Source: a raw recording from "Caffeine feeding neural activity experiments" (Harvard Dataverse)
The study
Five starved, tethered female Drosophila were imaged in repeated 4-min trials before, during and after drinking sucrose alone (one fly), or sucrose with 8 mg/ml (one) or 40 mg/ml caffeine (three). Controls are the pre-feeding trials and the sucrose-only fly; trials of one fly are repeated measures.

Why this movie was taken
It is a post-feeding trial of the only low-dose fly, starting 40.1 min after the start of its feeding trial (8 mg/ml caffeine + 8 mg/ml sucrose). No feeding is scheduled. All neurons express GCaMP6f and tdTomato. Top left: two-photon cross-section of the cervical connective (axons appear as ellipses; dorsal up, inferred; paired giant fibres at dorsal midline), green GCaMP6f (calcium), magenta tdTomato (anatomy), not motion-corrected, 0.48 µm/px across. Top right: motion-corrected GCaMP dF/F, black 0 or less, blue 40%, red 100%, orange 200%, yellow 300%, white 400% or more; F0 from this trial's dim frames, so slow baseline shifts between trials are hidden; residual motion can mimic signal, mainly at edges. Bottom: synchronised side view on an air-supported ball, head right, scale unknown. 243 frames, 0.986 s each (16 scans averaged), 0-239.5 s; moving legs and ball blur, steps unresolved.

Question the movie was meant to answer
After low-dose caffeine, does calcium activity in the connective change during the trial, where and when, and how does it relate to the fly's movement?

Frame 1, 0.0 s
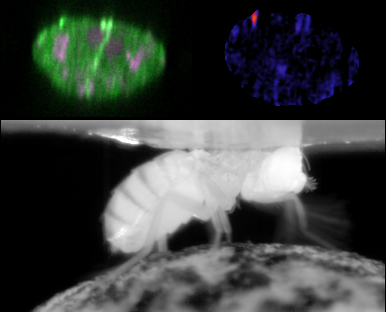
The cervical connective carries nearly all neuronal traffic between brain and ventral nerve cord: descending axons bring commands to the leg and wing circuits, and ascending axons report body state and ongoing movement. GCaMP6f brightens as spikes admit calcium into these axons, while tdTomato marks anatomy. The paired giant fibres at the dorsal midline are descending escape neurons. In other work, caffeine blocks adenosine receptors, inhibits phosphodiesterase and, at high doses, releases calcium from internal stores, so it could alter either axonal firing or calcium handling. This trial asks whether either shows up about 40 minutes after a low dose.

At the start, the fly is awake and active without obviously walking. Its middle and hind legs hold still on a ball whose pattern is sharp, while a foreleg sweeps ahead of the head fast enough to blur into a fan, probably grooming or reaching. The connective is mostly near baseline, with one dorsolateral axon or small bundle at roughly 100–200% dF/F and weaker signal near the giant fibres. The dorsolateral spot lies at the edge, where residual motion can mislead, but raw GCaMP is bright there too, so real activity is plausible. Whether it relates to the foreleg movement, one frame cannot tell.

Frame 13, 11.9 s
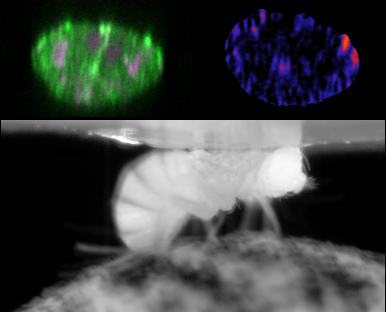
The fly alternates between standing with active forelegs and whole-body movement, and axonal calcium follows the movement with up to about a second of delay. At 1.0 s a small central focus reaches about 110% dF/F as a leg sweeps back, and at 3.0 s a hard push smears the ball while lateral axons on both sides approach 100%. At 4 s the ball is already sharp and the lateral spots are subsiding, so they are probably the tail of that push rather than activity at rest. By 5.9 s the body and ball are still and the connective is nearly silent, although the forelegs keep moving and the proboscis seems partly extended. Proboscis motor neurons sit in the brain, so that movement need not recruit many neck axons.

When leg and ball movement resume from 7.9 s, the central focus returns at roughly 70–90%. By 11.9 s the abdomen has curled down and a hind leg sweeps behind it, while dorsolateral axons opposite the initial spot reach about 150%. Raw GCaMP brightens there too, but the connective has shifted, so motion may contribute. Descending posture commands or ascending feedback could explain this; caffeine cannot be singled out.

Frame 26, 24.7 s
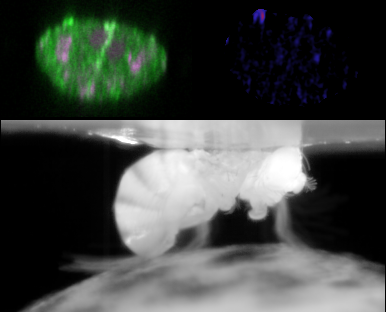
The axons move from scattered activity to near silence, although the fly keeps moving its appendages. At 13.9 and 15.8 s the legs under the body blur as if stepping or pushing, and the small central focus returns, holding about 100% dF/F at 15.8–16.8 s. By 17.8 s the abdomen has straightened and the forelegs sweep ahead of the head; the central focus has halved while dorsolateral axons on both sides approach or exceed 100%. The two groups are not exclusive, because at 19.8 s the central focus is back near 75% while the lateral axons are still bright. They probably accompany different but overlapping parts of the movement, though the dorsolateral spots lie at the motion-prone edge.

That activity fades over 20.8–22.8 s as the proboscis extends and the abdomen curls again. GCaMP6f usually decays within about a second, so firing probably fell progressively. At 24.7 s the proboscis is out and a hind leg sweeps behind the curled abdomen, yet only one spot at the dorsal edge remains. This weakens my posture explanation for 11.9 s, and supports proboscis extension needing few neck axons. Such brief, reversible changes do not point to a caffeine effect.

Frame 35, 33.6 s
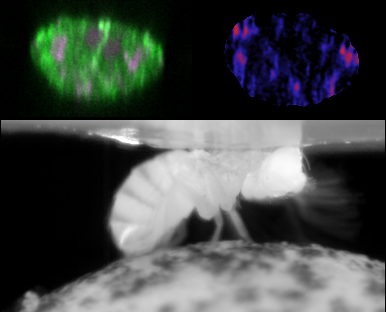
The fly switches from moving the ball to what is probably head grooming, and a different, broader set of neck axons becomes active. From 24.7 to 27.7 s the legs and ball blur while the proboscis starts to withdraw, yet the connective stays nearly silent apart from weak signal beside the giant fibres. So vigorous leg movement does not always bring widespread activity, and the link to locomotion that I drew at 11.9 s is weaker than I suggested.

By 29.7 s the proboscis is retracted; the central focus and a lateral bundle rise briefly at 30.7 s, then fade. At 33.6 s the ball is still, the middle legs are planted and the forelegs sweep rapidly before the head. Lateral axons on both sides reach about 100% dF/F, with smaller ventral foci. This resembles 17.8 s, supporting a grooming-related group, though quiet foreleg movement at 5.9 s argues against a fixed rule. Descending grooming commands or ascending foreleg feedback could produce it; the edge signals may include motion.

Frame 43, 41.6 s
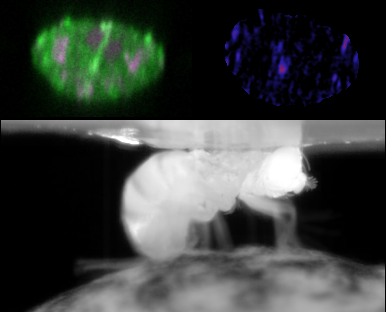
The fly moves from a brief bout of ball movement through a still pause into renewed leg movement, and axonal activity largely collapses before one central group returns. At 34.6 s the legs and ball blur strongly; lateral axons on both sides stay near 90% dF/F and weak calcium spreads through the connective, but the central focus is not prominent. By 36.6–37.6 s the middle and hind legs are planted, the proboscis begins to extend and most axons fall silent, although the forelegs still sweep. This weakens the grooming-related group I proposed at 33.6 s and again fits proboscis extension needing few neck axons.

From 38.6 s the legs move the ball again. The central focus reappears abruptly at 39.6 s, at about 80%, as the proboscis withdraws, and it holds near 65–70% through 41.6 s, with the abdomen curled tightly and a hind leg sweeping behind. Its interior position and repeated return make real activity likely. These axons may carry a particular stepping or pushing command, or leg feedback, rather than ball speed. Such reversible changes still do not isolate a caffeine effect.

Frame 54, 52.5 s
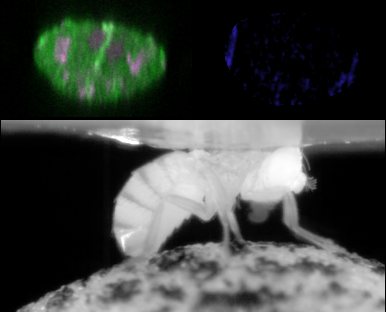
The fly sustains vigorous ball movement for several seconds with its proboscis out, and a distinct axon group stays active meanwhile. From 43.5 to 48.5 s the legs and ball blur strongly, the central focus disappears, and dorsal-midline axons hold roughly 50–80% dF/F; raw GCaMP brightens there too, so this is probably more than edge motion. The presumed giant fibres just beneath show no clear rise, giving no sign of escape drive. The 24.7–27.7 s bout also paired leg movement, an extended proboscis and weak signal there, which suggests descending drive or ascending feedback tied to this behavioural state.

As the proboscis withdraws at 49.5 s, dorsal-edge and dorsolateral axons on both sides jump to about 100–120% while the midline group fades. At 50.5 s the forelegs sweep before the head and lateral axons hold about 70%, partly reviving the foreleg-related group I had doubted; at 51.5 s the central focus joins at nearly 80% with the ball still moving. One second later, at 52.5 s, the legs are planted, the ball is still and the connective is almost silent, though the proboscis is out again, so proboscis extension alone does not sustain midline activity. So rapid a return to baseline argues against lasting, caffeine-driven calcium release.

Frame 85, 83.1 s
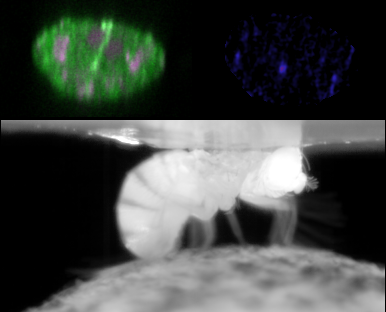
The fly spends most of this stretch pushing the ball with a curled abdomen, and its neck axons are mostly quiet apart from one clear burst. At 57.4 s weak calcium spreads through the central connective as the legs and ball blur. Calcium then stays low through pauses at 58–59 and 66–68 s and through the bout at 62.3 s, when hind legs sweep backward over a moving ball. The central focus returns at 69.3 s (about 55% dF/F), and at 73.2 s it reaches about 70%.

The burst follows: as the forelegs sweep ahead and the ball smears at 74–75 s, lateral axons on both sides rise to roughly 90–100%. At 76.2 s the proboscis extends and only dorsal-edge and dorsolateral spots stay bright; by 78.2 s, with the ball still moving and hind legs sweeping back, the connective is almost silent. At 83.1 s the central focus is back near 50%, with weaker lateral signal. The central axons therefore probably carry a stepping-pattern command or leg feedback rather than ball speed, although 41.6 s paired that focus with a backward hind-leg sweep. Foreleg sweeping over a still ball at 67.3 s recruits almost nothing, so forelegs alone cannot explain the lateral burst. No caffeine-specific change is evident.

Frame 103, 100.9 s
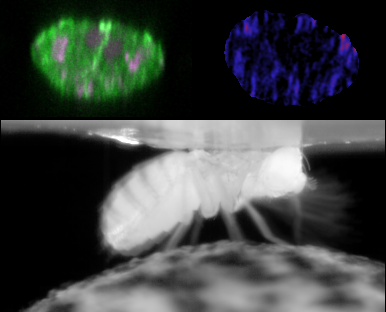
The fly passes from pushing the ball with a curled abdomen, through a stance, to foreleg sweeping with the abdomen straightened, and different neck axons are active along the way. At 86.1 s, as the legs and ball blur, weak calcium spreads through the connective. At 87.1 s dorsal-edge and dorsolateral spots on both sides flash to roughly 110–180% dF/F with the proboscis out, while the rest is quiet; raw GCaMP brightens there too, but this edge moves. By 89.1–92.0 s the ball still moves and the proboscis seems partly out, yet most axons are quiet and the central focus is absent, again separating it from ball speed.

At 93–94 s the proboscis is in, the forelegs sweep and weak calcium spreads widely as the abdomen starts to uncurl. At 95.0 s the legs are planted and the connective is nearly silent despite faint foreleg motion. As foreleg sweeping strengthens and the ball moves again, lateral and ventral axons rise slowly from 98.0 s; by 100.9 s activity is broad, with dorsolateral axons near 80%, while the giant-fibre region stays dark. This resembles 17.8 s, so these axons probably reflect a combined posture and foreleg state, through command or feedback, though edge motion may contribute. Rises on both sides of a silent stance cannot be assigned to caffeine.

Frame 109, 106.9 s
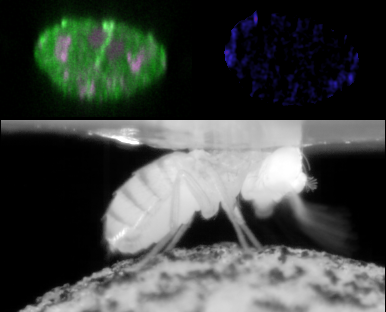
The axons follow two short bouts of leg and ball movement, and fall back toward baseline when the fly stands. During strong leg and ball blur at 101.9–102.9 s, lateral and ventral axons stay active, with dorsolateral axons slightly above 100% dF/F. By 103.9 s the middle legs are planted, the ball has slowed and the diffuse signal has nearly halved, though one dorsolateral spot stays near 100%. A second push at 104.9 s brings the broad signal back more weakly, and after the ball stops it fades over about 2 s, leaving the connective nearly silent at 106.9 s.

The forelegs sweep throughout and the abdomen stays fairly straight, so these cannot be sufficient, contrary to my explanation at 100.9 s. Locomotor drive or leg feedback fits this stretch better, though body movement could also add edge artefact, especially at the persistent dorsolateral spot. The central focus stays weak and the giant fibres show no clear rise. The proboscis emerges slightly in both quieter pauses, at 103.9 and 106.9 s. Recovery within about 2 s gives no sign of prolonged calcium release by caffeine.

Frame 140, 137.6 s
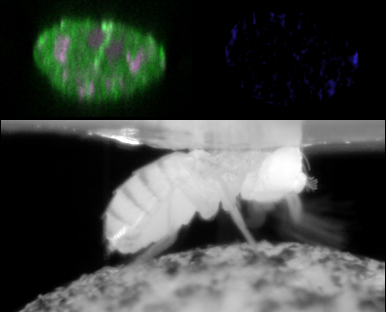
The neck axons are recruited in three movement bouts separated by near silence, and recruitment does not peak with ball speed. At 109.9–110.8 s, with the ball slow and the proboscis out, dorsal-edge and dorsolateral spots reach roughly 70–140% dF/F; raw GCaMP brightens there, so this is probably partly real despite the motion-prone edge. At 115.8 s the ball pattern smears and the central focus appears at about 75%. It fades as lateral axons on both sides build to about 120–130% at 118.8 s, when the ball blurs slightly less. The giant-fibre region is spared throughout.

The bout ends by 119.8 s. At 122.7 s some legs still step with the proboscis out, yet the connective is nearly silent, so leg and ball movement is not sufficient, which qualifies my locomotor explanation at 106.9 s. Lateral and central axons return at 124.7–126.7 s with leg movement, then give way to edge spots at 127.7 s as the proboscis emerges. While the fly stands at 130–132 s, only one dorsolateral spot persists. At 133.6 s the abdomen swings and the legs move; that spot reaches about 160% and the central focus about 70%. By 137.6 s the axons are near baseline. A state that excludes proboscis extension may favour recruitment. No lasting calcium rise that might suggest caffeine appears.

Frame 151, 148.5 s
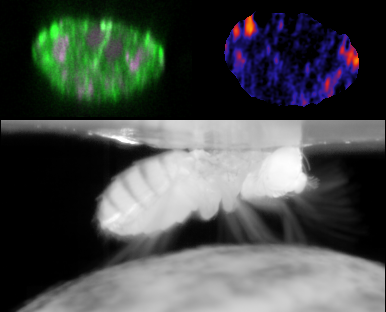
The fly breaks from its quiet stance into sustained leg movement, and activity passes from the central axons through the dorsal midline to the lateral axons. At 139.5 s all the legs blur, the ball pattern smears, and the central focus reaches about 100% dF/F. It holds near 65–70% until 141.5 s and fades at 142.5 s, as the forelegs start sweeping ahead of the head. Dorsal-midline axons rise to about 50–60% at 140.5–142.5 s with the proboscis in, so their pairing with proboscis extension at 43.5–48.5 s is not obligatory. Dorsolateral axons then build over about 6 s, with a far-lateral group on the opposite side, and both reach about 200% at 148.5 s as the abdomen lifts and the ball smears again.

Ball speed looks similarly high at 139.5 and 148.5 s, yet different axons are active, so vigour alone does not set the pattern. Leg coordination or posture, through command or feedback, probably matters more. Raw GCaMP also brightens dorsolaterally, so the rise is probably partly real despite edge motion. Because GCaMP6f decays quickly, the build-up suggests continued or increasing firing. The giant-fibre region stays dark. Caffeine's effect cannot be separated from that of movement here.

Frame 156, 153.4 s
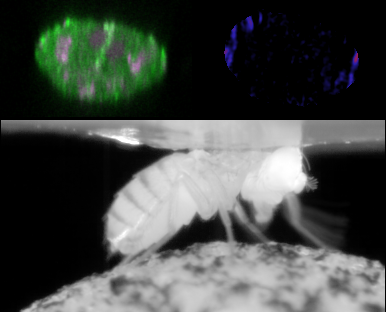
The fly stops pushing the ball and settles into a stance, and axonal calcium subsides with the leg movement, fastest in the interior and slowest at the lateral edges. Through 150.4 s the legs blur and the ball smears, while weak signal persists across the connective. The ball slows at 151.4 s; by 152.4 s the middle and hind legs are planted, the proboscis is extending and the diffuse signal is nearly gone. Foreleg sweeping continues, so it is again not sufficient.

The dorsolateral axons hold about 170% dF/F until 151.4 s, then fall to about 50% over 2 s. The far-lateral group opposite lags more: it is still near 120% at 152.4 s and 75% at 153.4 s. Strong firing that ended late, or slower calcium clearance, could explain why both edges outlast the interior. The dorsolateral axons also stayed bright after the abdomen dropped at 149.4 s, which weakens the posture link I suggested at 148.5 s. Part of the thin lateral rim at 153.4 s may be residual motion, because the connective has shifted. Recovery within a few seconds fits movement-linked drive or leg feedback; it gives no sign of caffeine-prolonged calcium.

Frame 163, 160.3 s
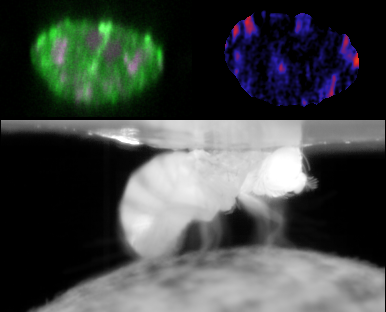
The fly resumes sustained leg movement, and neck axons are recruited in stages. By 154.4 s the legs blur, the ball smears and weak calcium has already spread through the connective. The proboscis is still out then and is retracted by 155.4 s, so the broad rise does not wait for retraction; when the proboscis comes out again briefly at 157.4 s, the lateral axons stay above 100% dF/F, so extension does not silence them either.

Lateral axons on both sides build to roughly 110–145% by 156.4 s and a ventrolateral group joins them, reaching about 100% at 158.3 s, consistent with sustained or increasing firing, though edge motion may add signal. The interior central focus shows weakly at 155.4 s, rises to about 70% at 158.3 s and dips. At 160.3 s the abdomen curls down and foreleg sweeping fades, yet the lateral axons stay active and the central focus returns. Locomotor drive or leg feedback therefore fits better than abdominal posture or foreleg sweeping.

Dorsal-midline axons rise from 159.3 s, before the curl, and raw GCaMP brightens there, again with the proboscis retracted. The giant-fibre region stays dark. This movement-linked rise cannot be attributed to caffeine.

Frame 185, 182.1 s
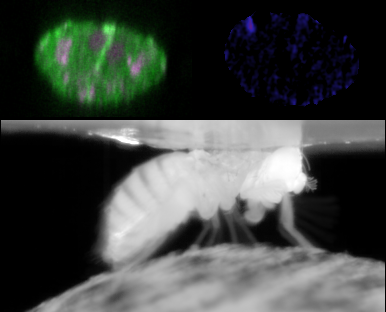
The fly keeps moving its legs while its neck axons fall quiet in steps, then activates a lateral group again as its posture changes, and finally slows. At 161–162 s, with the abdomen curled and hind legs sweeping behind, the central focus stays near 75–80% dF/F as the lateral axons decline; by 164.3 s they have fallen below about 50%. They rebound at 166.3 s, to about 115% dorsolaterally and 75% far-laterally, as the abdomen loosens and the forelegs sweep while the proboscis is coming out. The dorsolateral axons hold about 90% through 168.2 s with the proboscis fully out, and the connective is nearly silent only by 171.2 s, although the ball still smears. Leg movement is therefore not sufficient, and a state combining an extended proboscis with backward leg sweeps may need few neck axons, though it quiets them over seconds. Dorsal-midline axons rise weakly at 167–168 s, with the proboscis out.

By 175.2 s the proboscis is retracted, the abdomen uncurls and the forelegs sweep ahead. Dorsolateral axons exceed 100% from 176.2 s, with weak spread and opposite-edge signal that may include motion. At 182.1 s the legs and ball have slowed but not stopped, the proboscis is out and only a weak dorsolateral spot remains. Activity still follows behavioural state, through command or feedback, with no sustained rise to suggest caffeine.

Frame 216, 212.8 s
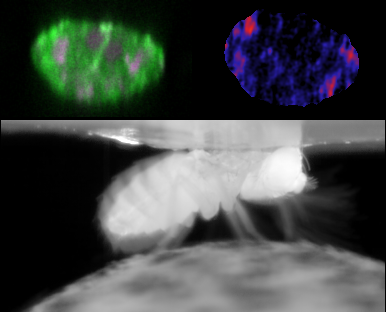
The fly passes from a slow, curled stance into repeated leg movement, and the same lateral axon groups return with it. From 183 to 188 s, with the proboscis out, the abdomen curling and the ball barely moving, the connective is close to silent, the longest such spell so far. A small focus beside the giant fibres brightens at 189–190 s, at the turn into movement, while the giant fibres themselves stay dark. By 192.0 s the proboscis is retracted and the legs and ball blur; dorsolateral, far-lateral and ventrolateral axons are active at about 75–135% dF/F, with the central focus near 80%. That focus recurs at 195.0 and 210.8 s.

Recruitment does not scale with ball speed. The ball smears heavily at 197.9 s with only weak, broad calcium, but moves less at 212.8 s, when lateral groups on both sides reach about 100% and the abdomen shifts. While the fly stands at 204.9–206.9 s with its forelegs sweeping, most axons quieten although the proboscis stays retracted, so retraction alone does not recruit them. One dorsolateral group instead climbs from about 75% to 180% by 207.8 s, when the legs are only beginning to move the ball again. Raw GCaMP brightens there, so it probably carries a separate signal, perhaps foreleg-related, despite edge motion. Nothing here isolates caffeine.

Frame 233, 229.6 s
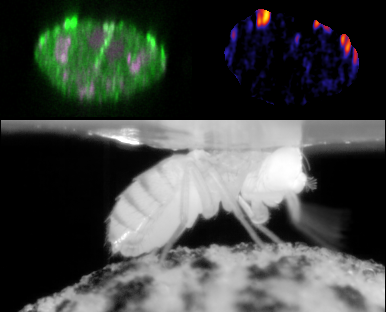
The fly drives the ball almost without pause until about 227.6 s, then stops, and its neck axons show their longest and strongest recruitment of the trial before splitting. During movement the legs blur and the forelegs sweep; lateral axons on both sides and a ventrolateral group stay at roughly 60–200% dF/F for about 15 s, and overall activity peaks at 226.6 s. The proboscis comes out briefly at 214.8 and 217.7–218.7 s without quieting them, so extension and silence are not tightly linked. A central focus near 70–75% joins at 221.7–223.7 s. The giant-fibre region stays dark.

At 228.6 s the fly halts with its proboscis out, and by 229.6 s the middle and hind legs are planted, the ball is sharp and the abdomen is lowered. Diffuse and ventrolateral calcium fades, yet spots at the dorsal edge reach about 200–300% on both sides. They appear within one frame, as the neighbouring dorsolateral spots dim and the connective shifts. They may therefore be the same lateral axons carried dorsally, or a second group that fires as the fly stops. Raw GCaMP is very bright there, so real activity is likely either way. It resembles 127.7 s, though the ball moved then. Standing therefore does not always quiet the axons at once; a local signal during stillness still cannot be assigned to caffeine.

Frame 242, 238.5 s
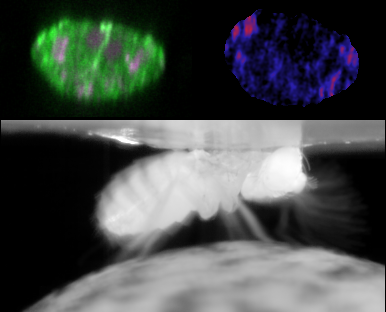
The fly stands for about 3 s, then moves again, and its neck axons quieten before being recruited in a new pattern. The dorsal-edge signal fades from 200–300% dF/F at 229.6 s to roughly 100% by 232.6 s, while the abdomen and the middle and hind legs hold still. Standing therefore does quiet these axons, but late, and posture alone does not sustain them. Foreleg sweeping has mostly stopped by 232.6 s, so a foreleg link remains possible, although sweeping resumes at 233.6 s without reviving them.

At 233.6 s the legs and ball already blur, yet the connective is nearly silent with the proboscis still out. The central focus returns a second later and holds about 60–90% from 234.6 to 237.5 s, including 236.5 s, when the abdomen curls and a hind leg sweeps back; the proboscis is in by 235.5 s. The focus fades by 238.5 s as the abdomen lifts and diffuse, dorsolateral and ventrolateral calcium rises to roughly 75–85%. Recruitment after movement onset favours leg feedback or a changing command over a simple start signal. The giant-fibre region stays dark. Activity remains brief and state-dependent to the end; from this trial alone no caffeine effect can be identified, and slow baseline shifts would be hidden.

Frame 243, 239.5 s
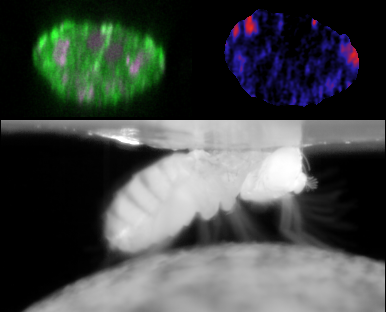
The fly keeps driving the ball as the trial ends, while its axonal activity narrows from a diffuse pattern to lateral groups on both sides. Within about a second the abdomen drops toward the ball and the ball pattern smears further, yet diffuse and ventrolateral calcium weakens. Dorsolateral axons and the far-lateral group opposite strengthen to slightly above 100% dF/F. More ball movement with less widespread calcium again argues against a simple speed signal, and the lateral rise during the drop shows that the abdominal lift at 238.5 s is not needed to keep these axons active.

A change in leg coordination, through descending command or ascending feedback, probably explains the shift. Raw GCaMP is bright at these edges in both frames, but the body movement could add artefact. The giant-fibre region stays dark. The trial therefore ends with movement-linked activity, and caffeine's contribution remains unresolved without the pre-feeding and sucrose-only trials.

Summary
The cervical connective carries descending commands and ascending body feedback, and GCaMP6f reports calcium that enters its axons mainly during firing. Through this trial, changing sets of axons became active and then fell back toward baseline as the fly changed behaviour. At 0.0 s it stood with sweeping forelegs and one bright dorsolateral spot. During leg movement a central focus came and went (about 100% dF/F at 1.0, 15.8 and 139.5 s), dorsal-midline axons stayed active at 43.5–48.5 s, and lateral groups rose at 74–75, 100.9–102.9, 117–119, 144–151 and 156–161 s.

Pauses usually brought near silence (52.5, 106.9 s), but ball movement at 171.2 s did too. From about 140 s the lateral axons, especially dorsolateral ones, were active more often and more strongly than before. Their longest bout ran from 212.8 to 227.6 s and held the peak of the trial (226.6 s). As the fly stopped at 228.6 s, dorsal-edge spots reached 200–300%, then faded by 232.6 s. At 239.5 s, lateral groups on both sides accompanied renewed ball movement. The giant-fibre region showed no clear rise.

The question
Partly answered. Calcium does change: briefly, reversibly and in particular axon groups, most often lateral, dorsolateral and central. It is moderately linked to movement, with calcium rising together with leg and ball movement or about a second after it (correlation about 0.5); the central focus averages roughly four times more during clear movement than when the ball is still. But 171.2 s (moving, nearly silent) and 206.8 s (standing, dorsolateral axons at about 150%) break any simple rule. In other work most recorded descending neurons encode walking and few encode speed (PMC9605690), and ascending neurons report behavioural states (PMC10076225), which fits.

Caffeine's contribution is not established. Average activity and its peak (25% dF/F across the connective) resemble those of a sucrose-only fly (27%) and an unfed fly (28%), and movement-linked bouts occur in the sucrose-only fly too. A high-dose fly, 36 min after feeding began, instead showed a single connective-wide surge to about 270%, lasting about 19 s at half height, while it stood still. Nothing like it appears here. This is one trial of the only low-dose fly, its own pre-feeding trials were not compared, slow baseline shifts are hidden and some edge signal is motion.

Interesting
1. The central focus returns at the same interior site (1.0, 39.6, 73.2, 139.5, 236.5 s) but is absent in other vigorous bouts (46.5, 171.2 s). It may carry a particular stepping command or leg feedback. I am fairly confident that the activity is real, but not of its role. Sparse driver lines with high-speed leg tracking, then silencing, could test this.

2. The proboscis extends repeatedly with no feeding scheduled, usually while most axons are quiet: while the fly moves, average activity with it out is less than half that with it in. Exceptions are the midline axons at 43.5–48.5 s and lateral axons at 157.4 and 217.7–218.7 s. Extension may belong to a brain-driven state with little neck traffic, although some ascending neurons track it in other work (PMC10076225). Confidence is moderate. Scoring extension in all trials and imaging proboscis motor neurons would test it.

3. Dorsal-edge spots flash mainly when the proboscis is out (87.1, 110.8, 228.6–232.6 s), sometimes as the dorsolateral spots beside them dim. They could be a separate group, or the same axons displaced as the connective shifts. Confidence is low. tdTomato-normalised traces with better motion correction would separate these.

4. Dorsolateral activity grows late in the trial, and did so even among moving frames with a straight abdomen (about 40% before 140 s, 80% after 190 s). Leg coordination, arousal or a slow drug effect could explain it. Following the same axons through the pre-feeding trials would test this.

